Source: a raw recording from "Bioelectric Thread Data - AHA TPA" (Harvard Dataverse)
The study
The authors make fibrin threads seeded with human iPSC-derived cardiomyocytes (WTC-GCaMP6f line), meant to carry excitation between pieces of heart tissue. This collection was made to test electrical coupling between one thread and two linear engineered heart tissues. It holds repeated trials on one preparation, so trials are not independent samples.

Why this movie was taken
It is a trial at day 2 of coupling, paced at 1.5 Hz. The mould was rotated so that the tissue not paced in earlier trials is stimulated (inferred to be at left). The upright bars are the engineered tissues; the crossbar is the thread. Left panel: raw fluorescence (voltage dye di-4-ANEPPS, per the data dictionary). Right panel: -dF/F, 0-5%, black-purple-orange-pale yellow; bright = depolarised. The trigger records 12 pulses, first at 0.29 s, then every 0.667 s; a pulse does not imply a response. 409 frames of 20 ms (each averaged from 1 ms frames) cover 0-8.18 s, the whole recording. The change is against a running 2 s baseline, lightly smoothed and damped in dim areas. Motion is uncorrected, so flicker at edges may be movement, and glow beside tissue may be scattered light. Use of a contraction blocker and µm per pixel are unknown.

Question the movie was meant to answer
When one tissue is paced at 1.5 Hz, where and when does the voltage signal change in the two tissues and the thread, and how does this relate to the stimuli?

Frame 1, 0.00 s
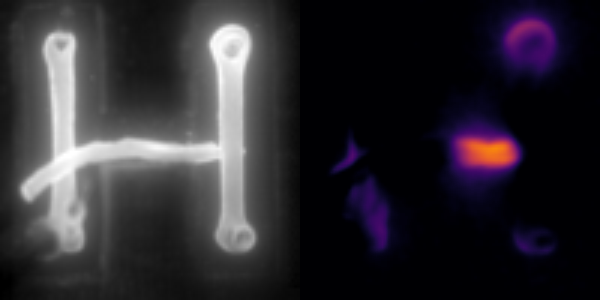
The system is three pieces of engineered human heart muscle: two linear tissues, each anchored around posts at its ends, and a fibrin thread of iPSC-derived cardiomyocytes that crosses over the left tissue and ends against the right one. In such cells, sodium and calcium currents drive each action potential, and gap junctions pass it to neighbours. Immature iPSC-cardiomyocytes also often fire on their own. After two days of contact, excitation can cross from tissue to thread only if cells have coupled at the junctions. Pacing the left tissue (inferred) tests whether each beat travels left tissue, thread, right tissue, or whether the parts beat independently.

No recorded pulse has come yet; the first is 0.29 s away. Even so, the third of the bridging thread nearest the right tissue is already depolarised, with a strong -dF/F signal, while the rest of the bridge and the shafts of both tissues are near baseline. The lit segment could be a travelling action potential caught midway, a locally firing patch, or cells isolated by poor coupling. One frame cannot separate these. Weaker signal at the right tissue's ends, at the left crossing and in the frayed lower end of the left tissue may mark cells rising or recovering, so other parts of the chain are probably active too.

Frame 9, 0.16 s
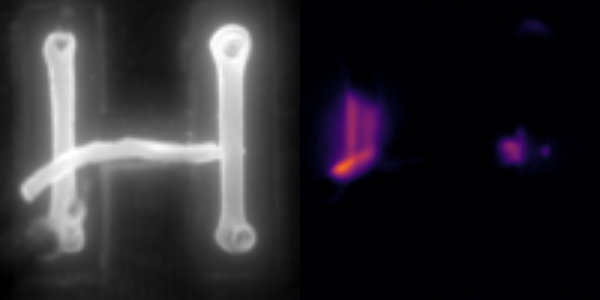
A beat is entering the upper left tissue and the thread from the crossing, while an earlier beat ends elsewhere. The left tissue just above the crossing depolarises first (about 0.05 s), its shaft higher up by 0.10 s, and the thread lying over it by about 0.15 s, where the -dF/F signal becomes strongest. This moving front points to a propagating action potential rather than contraction. Just before, the frayed lower left tissue repolarises, its signal gone by about 0.08 s, as expected if the beat came up from below the crossing. That tissue leads thread suggests gap-junction transfer from one to the other. As the first pulse is still 0.13 s away, no pulse recorded here can have caused it; it is spontaneous or belongs to pacing already under way.

The thread segment beside the right tissue repolarises over about 160 ms, first at the end nearest mid-thread, until only a patch at the junction remains. This is the order left by a wave that had travelled toward the right tissue, with potassium currents restoring resting voltage behind it. The right tissue's ends also fade and its shaft stays dark, so no beat is yet seen crossing that junction.

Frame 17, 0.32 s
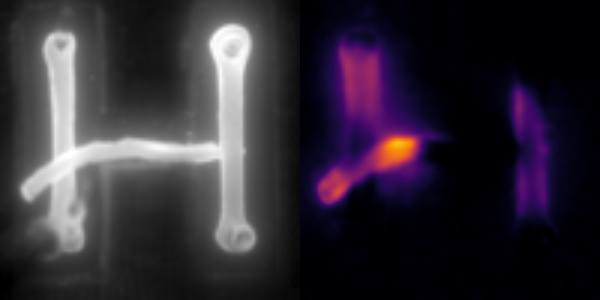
One beat is spreading in three directions from the left crossing: depolarisation climbs the left tissue nearly to its upper end, and in the thread it runs both to the free end and toward mid-thread. Cells at the crossing repolarise behind it, so this is a travelling action potential. Spread into the thread shortly after the adjacent tissue fits gap-junction coupling there. The left tissue below the crossing is dark because it has already fired and recovered: its own signal faded as the beat left the crossing.

As the last thread signal at the right junction fades, the right tissue weakly depolarises beside it at about 0.23–0.28 s, then up and down its shaft. This is probably delayed transmission from the thread: a weak junction needs time to charge the tissue beyond it. Local firing remains possible.

Both spreads precede the 0.29 s pulse, so their cause lies before it: spontaneous firing or pacing begun before the recording. Nothing visibly changes in the 30 ms after the pulse, and the depolarised upper left tissue is probably refractory.

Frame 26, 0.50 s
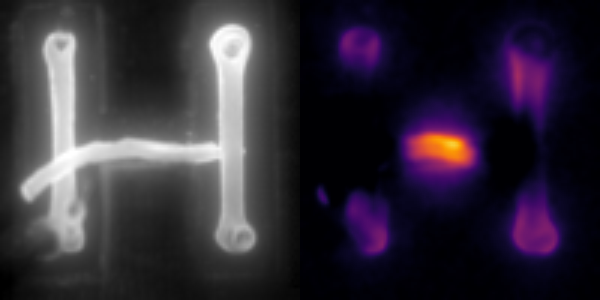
The beat is now travelling through mid-thread toward the right tissue. Its leading edge advances by more than a third of the span between the tissues in 180 ms, while the cells behind repolarise, leaving a short depolarised band. This steady, slow passage shows that mid-thread conducts, so the segment lit at the start was probably the tail of an earlier wave.

The right tissue repolarises first beside the thread junction, while excitation moves out to both ends. That order strengthens the case that the earlier thread beat entered there, though a local pacemaker at the same spot would look similar. In the left tissue the wave withdraws into the upper end as the shaft recovers.

A new beat starts in the frayed lower left tissue from about 0.40 s. Its lower end is half depolarised by 0.45 s and the muscle nearer the crossing by 0.50 s, so this activation climbs; it is not the previous beat arriving late from above. It follows the 0.29 s pulse by little more than 0.1 s and could be the paced response, delayed by slow spread through damaged muscle. One pulse cannot establish that.

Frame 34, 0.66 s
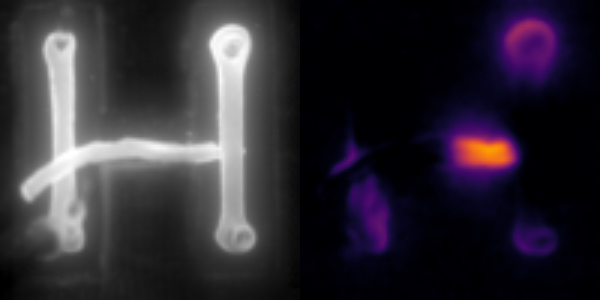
The thread's beat has nearly reached the right tissue. Its leading edge covered a little over a quarter of the span between tissues in 160 ms, while the cells behind repolarised at a similar pace. The depolarised band therefore keeps roughly its length, as expected of a propagating action potential. The right tissue beside the junction has repolarised, and its remaining signal has withdrawn to its ends, strongest at the upper one. The arriving beat can now test transmission, if those cells have regained excitability.

The left tissue's upper end has recovered. Below the crossing, excitation continues to climb: the lowest part fades first while the muscle just under the crossing is still depolarised, and by about 0.60–0.66 s a new signal emerges at the crossing itself. This resembles the prelude to the previous beat, and it makes the lower left tissue the probable source of both. No pulse falls in this interval, so the crossing's activity is not an immediate paced response, but it could be the late arrival of a beat started after the 0.29 s pulse.

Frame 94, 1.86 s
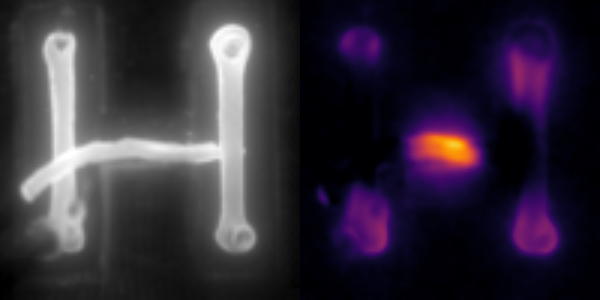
The preparation is repeating one activation sequence at the pacing rate: the pattern at 1.86 s nearly matches that at 1.20 s, one pulse period earlier. The first beat was probably part of a paced rhythm already under way before the first recorded pulse, since the left tissue has fired every 0.67 s from the start, whereas unpaced trials of this preparation beat only about every 3 s.

After the 1.62 s pulse, the frayed lower left tissue depolarises clearly by 1.78 s, a lag like that after 0.29 s. In the previous cycle, this signal climbed before excitation left the crossing, around 1.36–1.44 s, into the upper left tissue and then the thread. Late exit from the lower tissue probably explains the missing immediate response, although fixed timing alone does not prove capture.

The earlier thread beat reaches the right junction, and by about 1.55–1.60 s the right tissue fires there and conducts toward both ends, strengthening the case for transmission. Meanwhile, the next beat has reached mid-thread. Conduction is so slow that successive beats occupy different segments, so the right tissue probably answers an earlier pulse.

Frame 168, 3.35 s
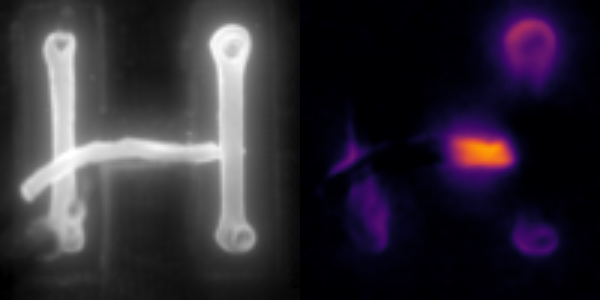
The three pieces are holding a 1:1 rhythm: the pattern at 2.69 s returns at 3.35 s, and the 1.86 s pattern returns at 3.19 s, two pulse periods later, with no dropped beat or alternation. It is not perfectly stable, however. The left tissue keeps time with the pulses, but the delay from tissue above the crossing to the overlying thread is creeping up by about 10 ms a beat, reaching roughly 0.14 s.

The left tissue leads the thread. Cells just above the crossing depolarise by 2.77 s, whereas the overlying thread lights strongly only at 2.85–2.93 s and then conducts both ways. This fits gap-junction transfer from tissue to thread, and the lengthening delay suggests a junction that recovers incompletely between beats.

The wave then crosses at a steady pace, nearing the right tissue by 3.35 s. At the same phase one cycle earlier, 2.69 s, the right tissue took roughly 0.2 s more to fire. That delay probably reflects weak coupling, with few thread cells charging a larger muscle.

If the pulses capture the lower left tissue, the route from pulse to the right junction takes about 1.3 s, so the right tissue answers a pulse nearly two periods old. Fixed timing cannot exclude a pacemaker running at the same rate.

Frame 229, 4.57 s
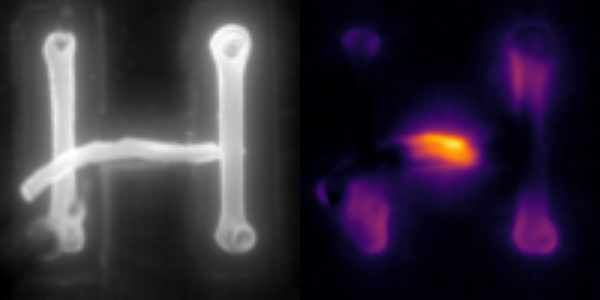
The preparation still holds its 1:1 rhythm: at 4.57 s each segment is in nearly the same state as one pulse period earlier, at 3.91 s, with no dropped beat or visible loss of signal. The tissue-to-thread junction is the exception to this steadiness. Its delay has grown to about 0.16 s, roughly half as long again as in the first recorded beat, so the thread slips later while the left tissue stays on time. That pattern suggests a junction with little recovery time to spare.

The order also repeats. The left tissue activates above the crossing by 4.07–4.15 s. The overlying thread follows strongly by 4.25 s and sends one wave toward its free end, where it dies out, and another toward the right tissue. The previous thread wave fades at the right junction by 4.15 s, and the right tissue fires beside it by 4.25 s, then conducts both ways.

The fronts move at roughly similar speeds in all three pieces, so slow conduction is not peculiar to the thread. It probably reflects immature cardiomyocytes with modest sodium current and gap-junction coupling.

After the 4.29 s pulse, lower-left signal is faint by 4.41 s and clear by 4.49 s. Its lower end has followed every pulse so far by about 0.15–0.16 s, as capture with slow local spread through the frayed muscle would give.

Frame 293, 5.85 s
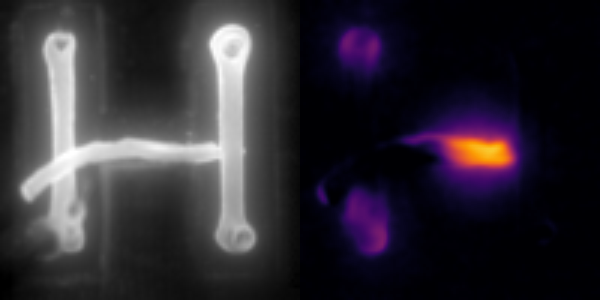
The thread has dropped a beat, breaking the 1:1 rhythm. The failure is at the left crossing: the left tissue above it depolarises on schedule at about 4.70 s and conducts to its upper end by 5.01 s, but the overlying thread, due near 4.88 s, shows no wave, and mid-thread is still silent at 5.13–5.27 s. Since the tissue-to-thread delay had been lengthening beat by beat, this is the Wenckebach pattern: each beat reaches the thread a little later, until one fails. Thread cells were probably still refractory, or weak coupling supplied too little current. In ventricular cell pairs, raising junctional resistance likewise first lengthens the delay and then causes block (PMC12740972).

The next beat succeeds. At 5.37–5.43 s tissue and thread activate only about 0.05 s apart, so transfer is much quicker after the long rest. The wave then crosses the thread in about 0.34 s instead of 0.43 s, so its lead over its earlier phase grows from about 0.1 s at the crossing to nearly 0.2 s at the right end. Rested thread cells are evidently more excitable all along the thread.

The right tissue answers the last thread wave near 4.9 s, finishes by about 5.6 s, and is then dark although its next beat was due near 5.6 s. Its silence follows the thread's missed beat, strong evidence that it depends on the thread rather than on a pacemaker at the same rate. The new wave is just reaching that junction.

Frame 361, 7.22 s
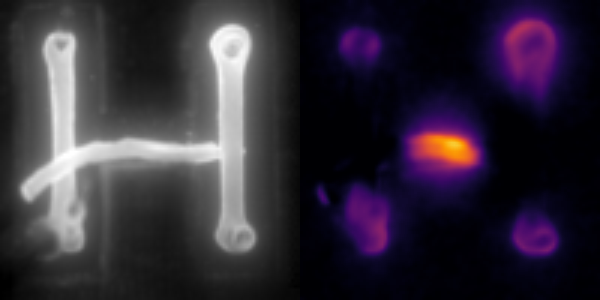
The chain has recovered and conducts 1:1 again, but the delay from left tissue to thread is lengthening. The left tissue's two ends are in nearly the same state at 6.56 s and 7.22 s, one pulse period apart. The thread wave at 7.22 s sits slightly behind its 6.56 s position, and its 5.85 s position is reached again only at 6.64 s, about 0.12 s late relative to the pulses. Part of that lag arises at the crossing, where the delay rises from about 0.05 to 0.10 and then 0.13 s; the rest arises as thread conduction slows back toward its earlier pace. A quick first transfer, a large added delay, then a smaller one resembles Wenckebach conduction, probably because shorter rest leaves junction and thread cells less recovered. Too few cycles are visible to call this periodic.

The right junction behaves the same way. After its pause the right tissue fires at about 6.0 s, only some 0.2 s after the wave reaches the thread's end, against 0.3 s in the 1:1 run. One beat later it takes about 0.24 s, firing beside the junction at 6.80–6.90 s as the thread wave fades there. Its ends are still depolarised at 7.22 s, though nearly recovered at 6.56 s. Its beat has shifted later along with the thread's, strengthening the case that the thread drives it. Tissue again leads on the left: cells above the crossing depolarise by 6.80 s, the overlying thread by 6.90 s.

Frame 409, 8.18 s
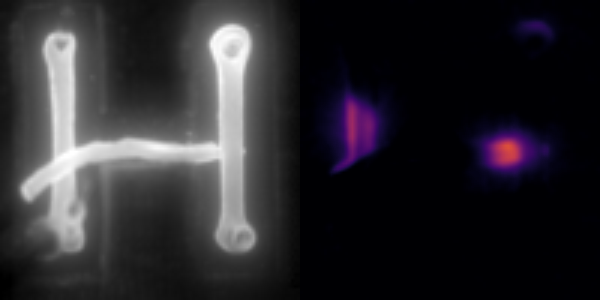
The chain carries another beat 1:1, but tissue-to-thread transfer is still slipping later. The left tissue stays locked to the pulses, matching its 7.22 s state near 7.86–7.94 s, whereas the thread wave regains its 7.22 s position only by about 7.94 s, roughly 0.04 s late. The delay at the crossing is now about 0.16 s, as long as in the last beat that got through before the drop. At 8.18 s, one period after 7.52 s, tissue above the crossing is again depolarised, yet the overlying thread has barely lit and the previous thread wave is brighter at the right junction. This repeats the lengthening seen before the dropped beat and supports Wenckebach-like conduction, probably from incomplete recovery of weakly coupled cells. The slip reaches its old limit in fewer beats this time.

The right tissue fires beside the thread at about 7.5–7.6 s and conducts to both ends; its delay after the thread wave has also lengthened, to about 0.27 s. After the last pulse, at 7.62 s, lower-left signal becomes clear by 7.86 s and fades as the crossing activates from 8.02 s, favouring upward conduction. Recording stops before that beat enters the thread, so its transfer, or another drop, remains unknown.

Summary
The cardiomyocytes form a chain: left tissue, thread, right tissue. In each beat, the frayed lower left tissue depolarises first, and excitation climbs to the crossing and the upper left tissue. The overlying thread follows and conducts one wave to its free end and another steadily to the right tissue, which fires beside the junction and then toward both ends. From pulse to right junction takes about 1.3 s and to the right tissue's ends about 1.6 s, so up to three successive beats occupy different segments at once (0.50 and 1.86 s). The rhythm was already running at 0 s.

The thread conducted 1:1 until about 4.7 s, but the delay from left tissue to thread grew beat by beat, from about 0.11 to 0.16 s. The next beat, due in the thread over the crossing near 4.88 s and in mid-thread a little later, failed although the left tissue fired on time; the right tissue then missed its beat, due near 5.6 s. After this rest, transfer took only 0.05 s and the thread conducted faster (0.34 instead of 0.43 s along the bridge). The delay then lengthened again, back to 0.16 s by 7.54 s. This is Wenckebach-like conduction into the thread, probably from incomplete recovery at a weak junction.

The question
Largely answered. Signal appears first at the frayed margin of the lower left tissue, about 0.1 s after a pulse, and in its lower end at 0.15–0.17 s. It reaches the tissue above the crossing at about 0.4 s, the thread over it at about 0.5 s, the thread's right end at about 1.0 s and the right tissue at about 1.3 s, nearly two periods after the presumed pulse (1.86, 2.77–3.35, 4.07–4.57 s). The left tissue follows all 12 pulses; the thread misses one beat, and the right tissue's matching silence strongly supports transmission through the thread. Capture is likely. In this movie pacing precedes the recording and never stops or changes rate, but in a 0.5 Hz trial the lower left tissue follows each pulse by about 0.14 s, and unpaced, before the mould was turned, the preparation beat only every 2.6–3.1 s. The left stimulation site is still inferred.

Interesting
First, the junction into the thread shows a Wenckebach cycle: lengthening delay, failure, quick recovery. One drop is seen here, but repeated trials at this rate on the same preparation drop beats after the same lengthening, twice in one of them, so I am confident of the pattern. The steps do not shrink steadily as in a textbook cycle. Premature pulses at several rates would measure the junction's refractory period.

Second, excitation is slow in all three pieces, so a depolarised band occupies only part of the thread, and it is rate-dependent: at 0.5 Hz the whole route from pulse to right tissue takes about 0.8 s. Low sodium current or sparse gap junctions could explain this; strands of mouse stem-cell-derived cardiomyocytes also conduct slowly, about 5.5 cm/s against 35 cm/s for primary cells (PMC4585316). I am confident of slowness, not of cause. Calibrated velocity maps, sodium-channel block and connexin-43 staining would help separate them.

Third, the right junction also recovers slowly: the right tissue fires about 0.3 s after the wave reaches the thread's end, but 0.19 s after the pause, then 0.24 and 0.27 s. Few thread cells charging a larger muscle could cause this, which is moderately likely. Faster pacing also lengthens transfer between weakly coupled ventricular cells, through smaller calcium current (PMC12740972). Pacing the right tissue would test for directional asymmetry, and cutting the thread would test whether right-tissue beats depend on it.

